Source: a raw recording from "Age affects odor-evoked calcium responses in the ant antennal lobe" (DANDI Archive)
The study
The authors image odour responses in the antennal lobe of living clonal raider ants (Ooceraea biroi), asking whether odour coding differs between young, nurse-like ants (about two weeks) and older, forager-like ants (about two months). Ants receive five general odorants and two alarm pheromones, at 3% or 48% in paraffin oil.

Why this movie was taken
It is one of many recordings in that comparison, not chosen for what it shows. A 61-day-old worker receives 48% 4-methyl-3-heptanol (alarm pheromone), triggered from 2.4 to 7.4 s. GCaMP6s reports calcium in Orco-positive olfactory sensory axons in the glomeruli. Right antennal lobe; up lateral, right anterior (the picture may be rotated or mirrored). Top row: mean of 4 planes, 25-70 µm deep; bottom: mean of 4 planes, 85-130 µm deep; glomeruli elsewhere are missed. Left: fluorescence, contrast set per row. Right: smoothed dF/F against the first 3 volumes (dark grey no change, brighter a rise, black a fall). Two-photon, 40 volumes 1.21 s apart, 0 to 47.18 s; 0.385 µm per pixel. Planes were aligned in x and y only, so depth shifts can cause flicker or lobe-wide mottling; bleaching is uncorrected.

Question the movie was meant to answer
Does calcium in the imaged glomeruli change around the odour, and if so where, when and for how long?

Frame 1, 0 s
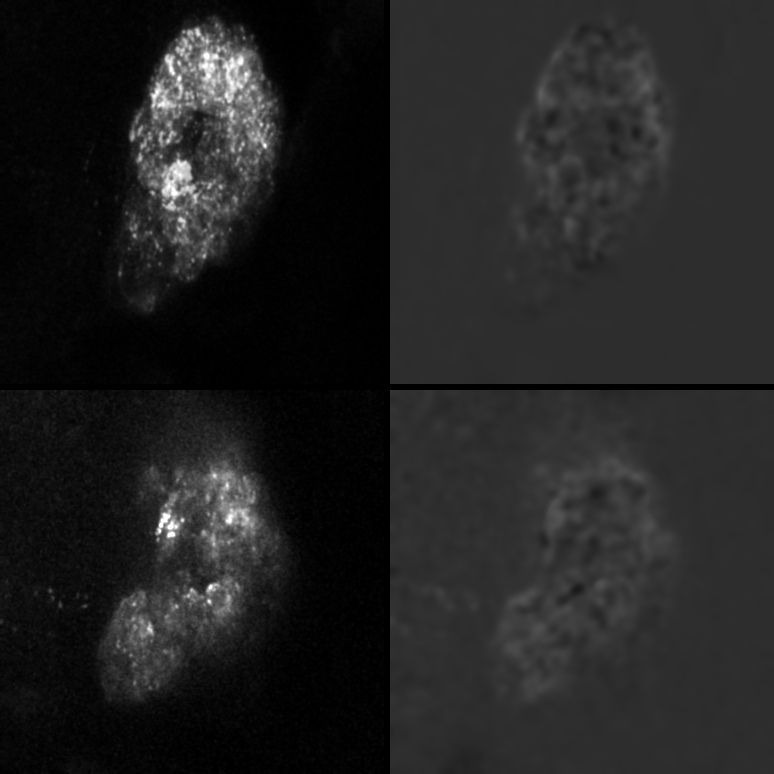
The tissue is the right antennal lobe of a 61-day-old, forager-age worker, where olfactory sensory axons from the antenna end in glomeruli. In insects generally, neurons expressing the same odorant receptor, paired with the co-receptor Orco, converge on the same glomerulus, so an odour's identity becomes a spatial pattern of active glomeruli. Odour binding opens the receptor–Orco channel on the antenna, spikes travel down the axons, and calcium enters the terminals, driving transmitter release onto projection neurons and local neurons. GCaMP6s sits in the sensory axons alone, so the signal reports input to the lobe rather than its output. The test is which terminals 4-methyl-3-heptanol, an alarm pheromone, recruits, and for how long.

The lobe is now at rest, before the odour trigger. Axon terminals fill it with punctate fluorescence around a dimmer core in the shallow planes, probably neuropil with few sensory endings. One compact patch medial to that core and a cluster at the posterior edge of the deep planes stand out, but resting brightness may reflect reporter level or axon density as much as calcium. The change map shows only fine mottling, with no glomerulus-shaped rise, so no response is yet under way.

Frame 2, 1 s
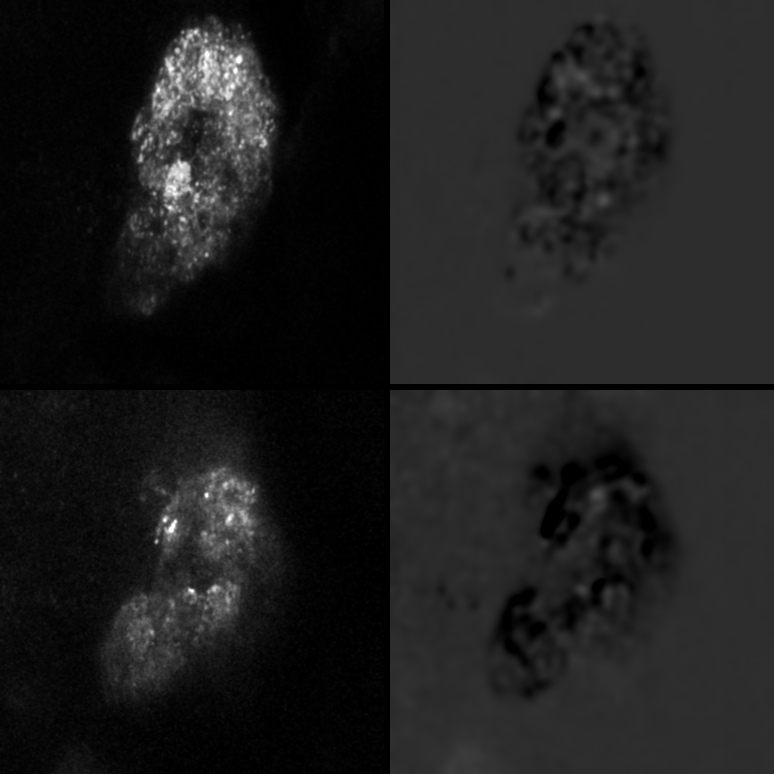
The sensory axons are still without odour, as the trigger is more than a second away, and no glomerulus shows a coherent calcium rise. The deep planes instead dim along the lobe's posterior and lateral rim and in the posterior-medial lobule, with a weaker, patchy dimming in the shallow planes. A drop in spontaneous firing could lower terminal calcium, but it should follow whole glomeruli. These losses trace tissue edges and bright clusters, and the individual puncta rearrange at the same moment, so the brain has probably shifted in depth, bringing different terminals into the imaged planes. Live ant brains do move, for instance with muscle contraction or haemolymph pumping.

The compact patch medial to the shallow core stays bright without rising, so its terminals hold a steady resting signal. Because this volume is part of the baseline, a later odour response must exceed this movement-related change and fill a glomerulus-sized area over several volumes.

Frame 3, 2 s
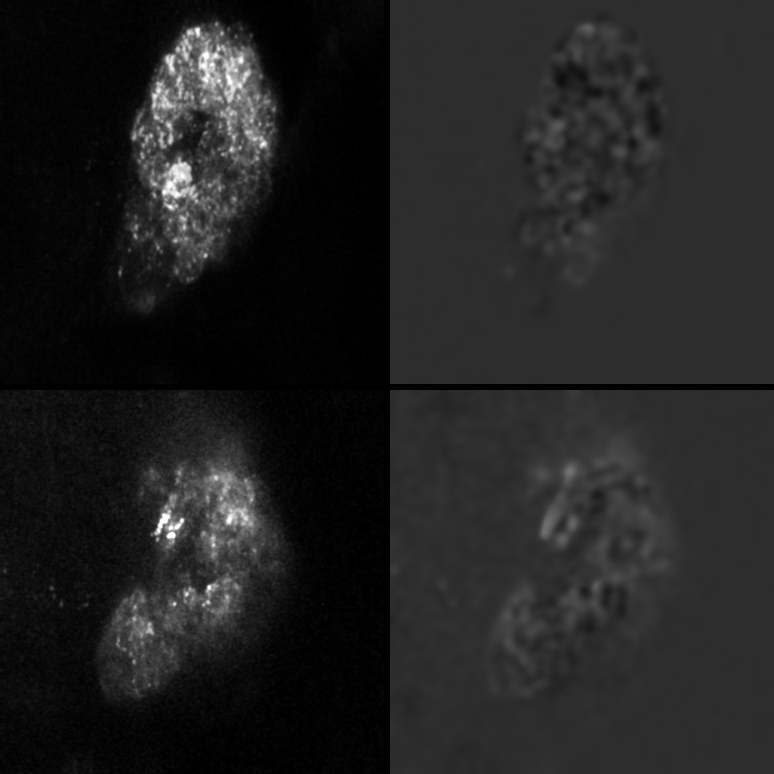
The sensory terminals show no odour response yet. The trigger falls at about this volume, but vapour still has to reach the antenna, and spikes and GCaMP6s take further time to produce a visible rise. The losses of a second ago have reversed: the deep posterior cluster, the lobe's rim and the posterior-medial lobule all regain fluorescence together, their puncta sharp again. Such a brief dip and return across separate regions, following tissue edges, fits the brain moving out of the imaged depth and back, and strengthens the earlier reading over a pause in firing.

The posterior cluster now sits slightly above baseline, but this volume is averaged with the dimmed one, so that modest rise partly reflects the low reference and does not show recruitment by the pheromone. The shallow planes keep fine, mixed mottling, and the compact patch medial to the core still holds its steady resting signal.

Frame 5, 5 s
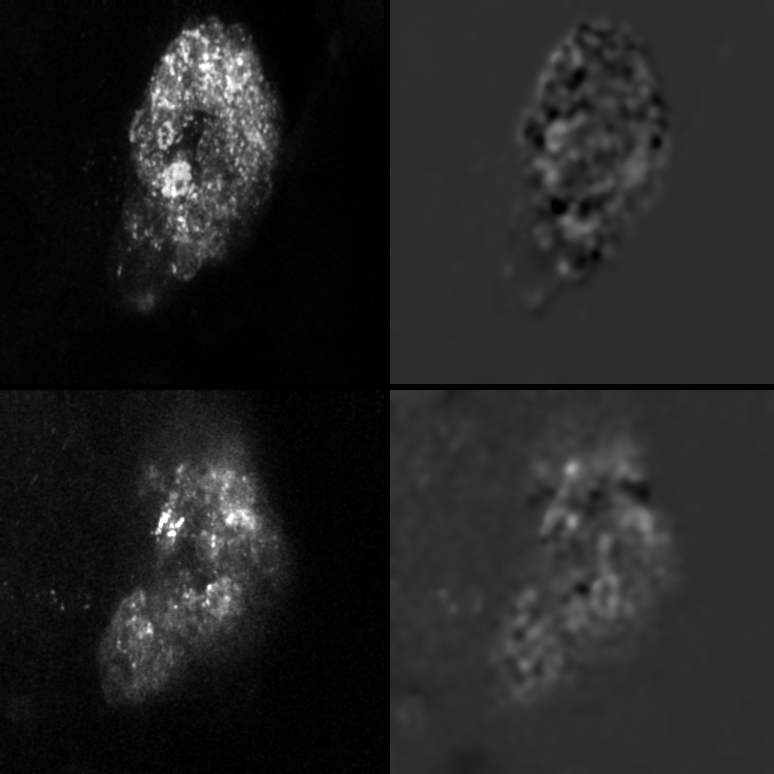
The pheromone is probably reaching the antenna, and one deep glomerulus may be starting to respond. In the anterior-medial region a ring of terminals, level with its surroundings a volume ago, now stands about 30-40% above baseline along its lateral edge and through its centre. Onset between 1 and 2.5 s after the trigger suits vapour travel, spikes and the rise of GCaMP6s. The deep terminals otherwise hold nearly the arrangement they had at rest, so the brain has moved little there, which makes displacement a weaker explanation for this ring. One volume is not enough to settle it.

A patch in the anterior-lateral lobe brightens over the same two volumes, but a dark band directly lateral to it appeared first, so shifted terminals could explain it. Just posterior to the shallow core, a small ring sharpens by about 10% while mottling strengthens around it, which fits a slight depth change. Such rings probably outline single glomeruli: in bees and several other insects, sensory axons end mainly in the outer rind, leaving the centre to other neurites. The compact patch medial to the core remains bright without a rise, giving no sign that the pheromone recruits its axons.

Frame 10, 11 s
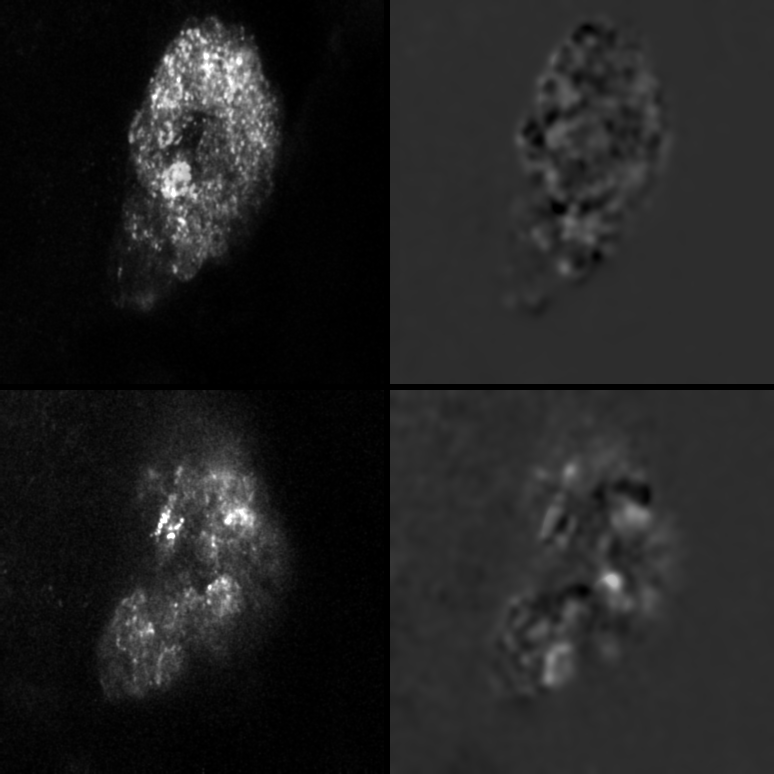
A few groups of deep sensory axons now hold raised signal for several volumes, and the anterior-medial glomerulus is the strongest candidate for pheromone input. Its gain climbs from about 40% at 6 s to nearly 80% at 10-11 s, concentrated in its lateral rind, while its outline stays in place to within about half a micrometre. A smaller, fainter spot anterior to it rises along with it. Within the posterior-medial lobule, a glomerulus-sized patch on the anterior-medial side separates from its surroundings between 5 and 7 s and peaks near 45% at about 10 s, while terminals not obvious before appear there in the fluorescence. The anterior-lateral patch persists.

These signals outlast the trigger, which ended at 7.4 s; lingering vapour or GCaMP6s's slow decay could explain that. Sparse recruitment would also fit earlier work in this species, where alarm pheromones activate only a few glomeruli. A sustained depth shift could still add to them, because losses border the two anterior signals and mottle the lobule.

The far-lateral spot instead jumps up and down between volumes, so movement probably drives it. The shallow ring dims and blurs, weakening its candidacy, and the compact patch shows no clear rise.

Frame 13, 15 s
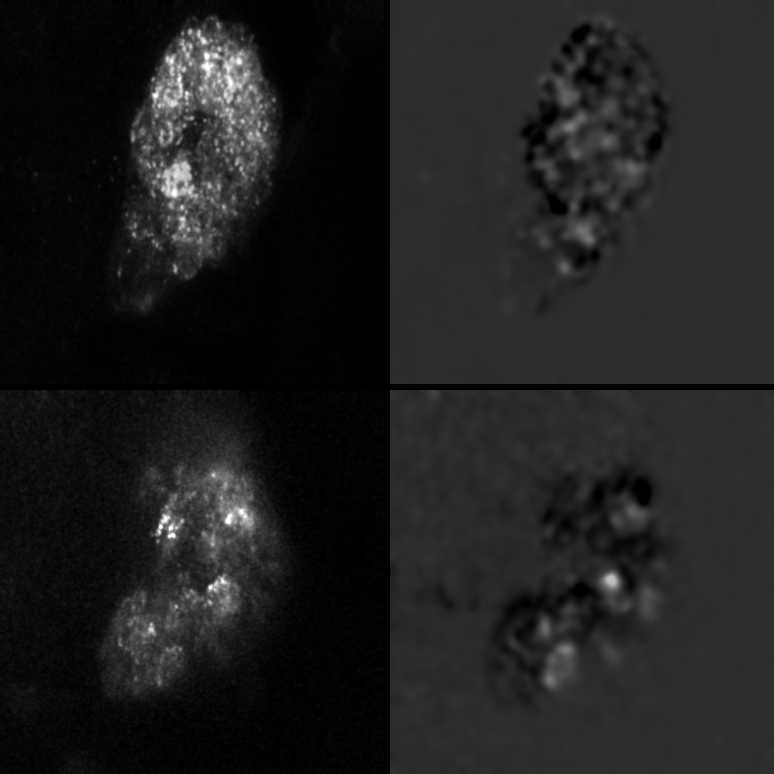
The anterior-medial glomerulus is probably receiving pheromone-driven input, and it still holds a gain of nearly 80% more than seven seconds after the trigger ended. At 12 s the deep terminals lie almost exactly as they did at rest, and the deep lobe averages no change, yet this glomerulus, the lobule patch and the anterior-lateral patch are all raised. A lasting shift of the brain should have rearranged the surrounding terminals too, so it explains the gains less well. GCaMP6s usually loses most of its signal within a few seconds once calcium falls, so slow sensor decay also explains little; vapour lingering at the antenna, or sustained firing, is more likely.

The lobule patch has a bright rim, like one glomerulus with axons in its rind, but it is already slipping from its peak. The anterior-lateral patch remains ambiguous beside its dark lateral neighbour.

At 15 s most of the surrounding deep lobe dims abruptly, by about 13%, including the lobule's rim, while losses strengthen in the shallow planes. This probably reflects a depth shift rather than inhibition. The anterior-medial focus hardly changes; the lobule patch stays visible but weaker, and the anterior-lateral patch loses more than half its gain.

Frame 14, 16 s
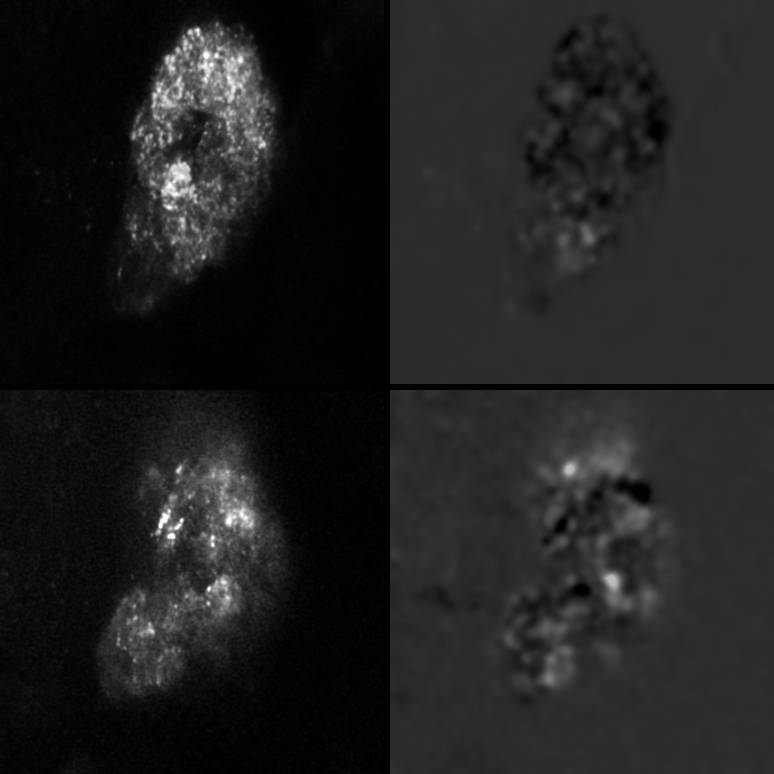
The antennal lobe is moving again, and the sensory axons show no convincing new recruitment about nine seconds after the trigger ended. In the deep planes, the posterior cluster's puncta stretch into parallel streaks pointing laterally. A bright spot appears beyond its lateral end while losses open within it, so those terminals were probably displaced or replaced by others from a neighbouring depth. A diffuse gain along the lateral rim arises in the same volume and probably shares that cause. The shallow puncta smear too, and much of that tissue dims.

The posterior-medial lobule regains much of the signal it lost at 15 s. Recovery within one volume, during obvious motion, supports a depth shift over inhibition.

The anterior-medial glomerulus is nearly unaffected by either disturbance, its lateral rind still about 75% above baseline. A signal that ignores movements this visible in the tissue around it is more likely calcium than displacement. The lobule patch also remains raised, though it now stands out less from its surroundings. The anterior-lateral patch persists beside a strong lateral loss, so lingering pheromone input and displacement both remain possible there.

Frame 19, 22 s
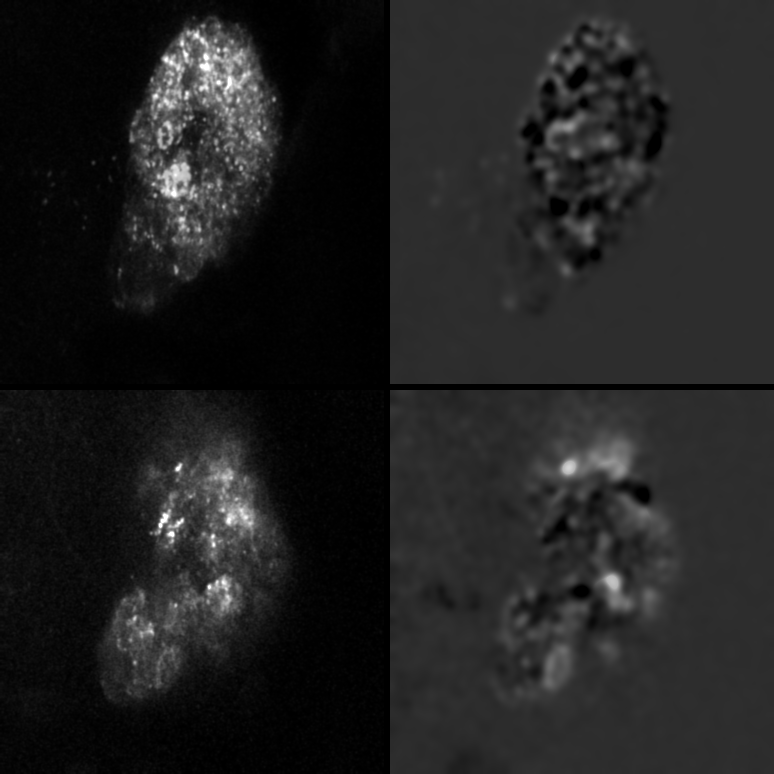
The candidate axons now follow different courses almost 15 s after the trigger ended. The anterior-medial glomerulus holds a plateau near 80%, with no return toward rest, and the fainter spot anterior to it has crept up to nearly 30%. In the posterior-medial lobule, the patch has slipped from about 45% at its peak to roughly 20-30%, although it now resolves into an oval ring of terminals around a dimmer centre, visible in the fluorescence as well as the change map. This strengthens its reading as one glomerulus with sensory axons in its rind, but the ring's shape does not prove that the pheromone activated it.

Movement still affects what is sampled. The spot beyond the posterior cluster and the gain along the lateral rim fade at 19 s and return by 22 s; the shallow ring posterior to the core blurs and resharpens in the same volumes, so its changes probably reflect depth rather than firing. The anterior-medial plateau rides through that swing. The anterior-lateral patch weakens by 22 s.

Unequal time courses argue against one shared displacement. They would fit receptor types that differ in how long lingering pheromone keeps them firing, though the lobule's losses may also include depth change.

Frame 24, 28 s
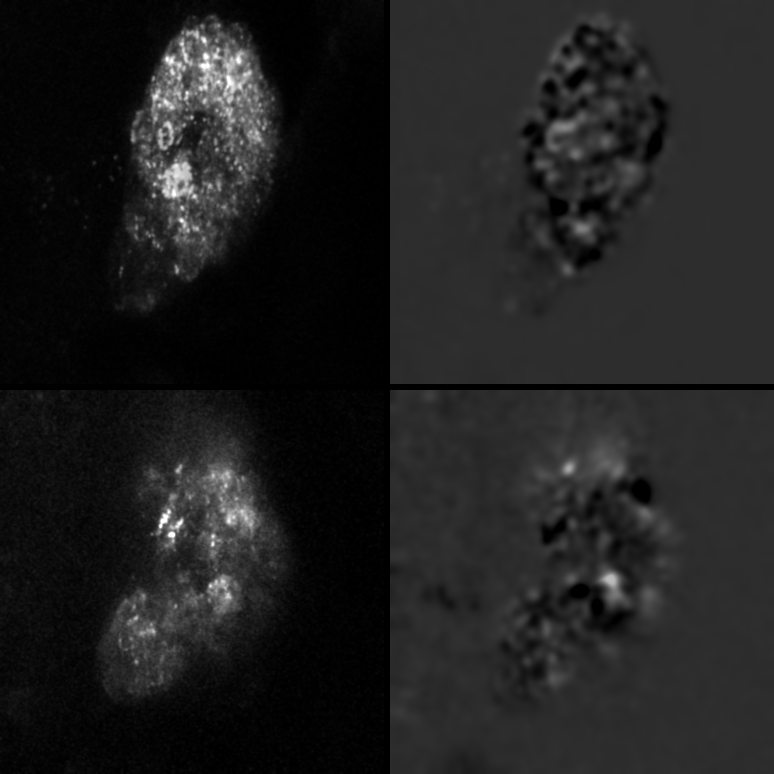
The posterior-medial lobule's ring of axons loses most of its raised signal, ending a decline that began near 10 s, while the anterior-medial glomerulus stays active-looking. The lobule ring weakens abruptly by 23 s, partly re-forms at 24 s, then breaks into patches, leaving only about 10% at 28 s. Neighbouring terminal outlines in the lobule blur as well, so slipping depth makes the steps, but a gradual fall underlies them. That shape would fit vapour clearing from a weakly driven receptor type; the moment when firing stopped cannot be read.

The anterior-medial gain dips to about 50% at 23 s and returns to over 70%, about 20 s after the trigger ended, so movement modulates it without removing it. Losses on its posterior and medial sides deepen slowly, which may combine slight drift and bleaching. The lateral rim and the spot beyond the posterior cluster dim together at 25 s, recover at 27 s and dim again, consistent with continuing brain movement. The compact shallow patch stays steady, giving no sign of recruitment.

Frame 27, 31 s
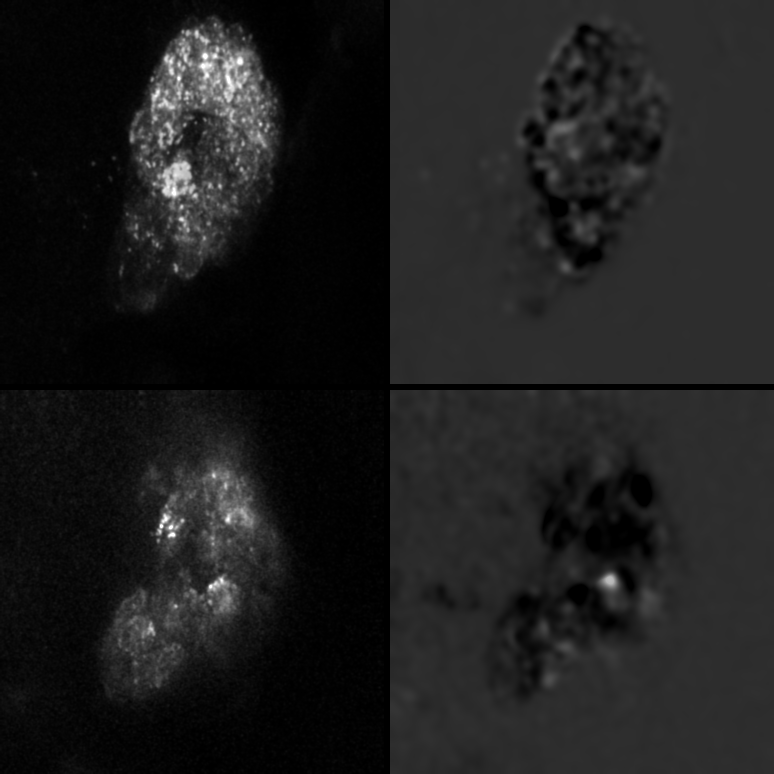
The brain jolts again at 31 s, nearly 24 s after the trigger ended, and the sensory axons show no new recruitment. From 28 to 30 s the deep terminals change little, apart from a brief gain along the lateral rim at 29 s. Then, within one volume, most of the lateral deep lobe falls below baseline, while the posterior cluster's streaks collapse into compact puncta. The shallow ring posterior to the core blurs at the same moment. This resembles the losses at 1 s and 15 s; because the first came before the odour, such dimming needs no pheromone, and a depth shift remains likelier than inhibition.

In the posterior-medial lobule, rounded glomerular outlines resharpen, yet the patch that was raised earlier now sits near baseline. Seeing its rind clearly is therefore not enough to produce the earlier gain.

The anterior-medial glomerulus gives the more telling comparison. The dimming at 1 s pulled it about 20% below baseline along with the lobe; in this similar dip its lateral rind stays over 60% above. A new loss directly anterior shows that displacement shapes the gain's edges, but sustained input probably accounts for much of it.

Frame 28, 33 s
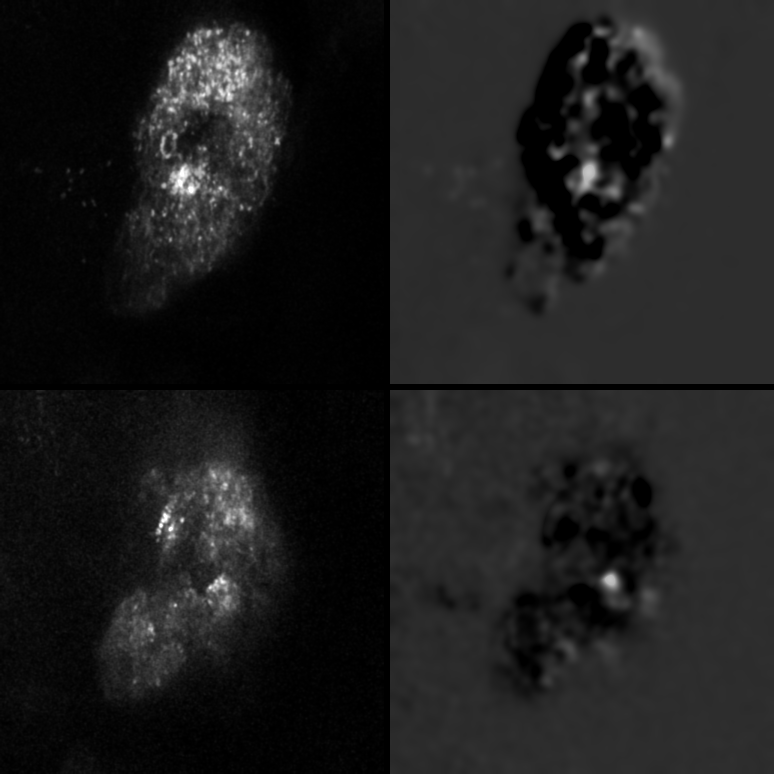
The antennal lobe makes its largest sideways shift so far, about 25 s after the trigger ended, and this shift accounts for nearly all the change in the sensory axons. Within one volume the shallow neuropil moves some 3 µm anteriorly: its posterior half falls far below baseline while a thin gain appears along the anterior-lateral rim. The ring of terminals posterior to the core snaps back into sharp outline as neighbouring puncta vanish, so depth has probably changed too.

The compact patch shows its first strong gain, but only on its anterior side, as expected if steadily bright terminals moved that way. It is not evidence of late recruitment by the pheromone.

The deep axons hardly move. The lateral lobe stays about as dim as at 31 s, and the posterior-medial lobule dims a little further, so the depth displacement there persists. Planes are scanned in sequence, so a brief movement could affect mainly the shallow ones. The anterior-medial glomerulus keeps its full gain, about 70%, with its dark neighbours, unmoved by a jolt that displaced the tissue above it.

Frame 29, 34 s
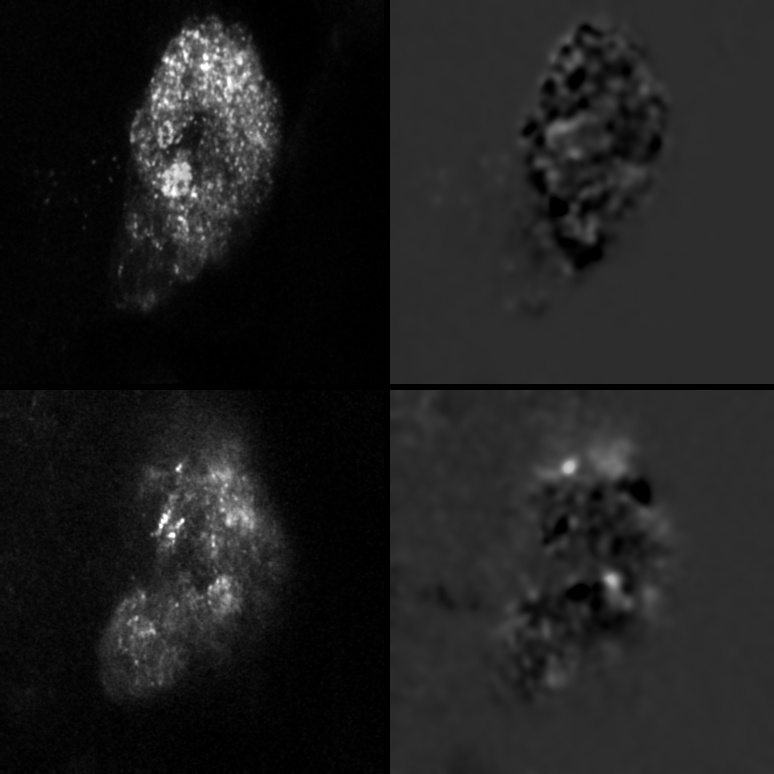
The antennal lobe springs back almost to its resting position, and the shallow sensory axons recover with it, about 27 s after the trigger ended. Within one volume the shallow neuropil moves posteriorly, its dense puncta return, and the deep loss across its posterior half shrinks to scattered spots. The compact patch regains its full outline as its one-sided gain disappears, confirming that displacement, not late recruitment by the pheromone, produced that gain.

The deep axons shift at the same time: the posterior cluster splits into parallel streaks, while the spot beyond its lateral end and the diffuse gain along the lateral rim reappear together. This is the pairing seen at 16 and 22 s, so the brain has probably returned to a similar position, and these terminals need not have fired again.

The anterior-medial focus weakens slightly but keeps its dark neighbours. In the posterior-medial lobule, a small medial gain appears amid mottling, too brief so far to count as a response.

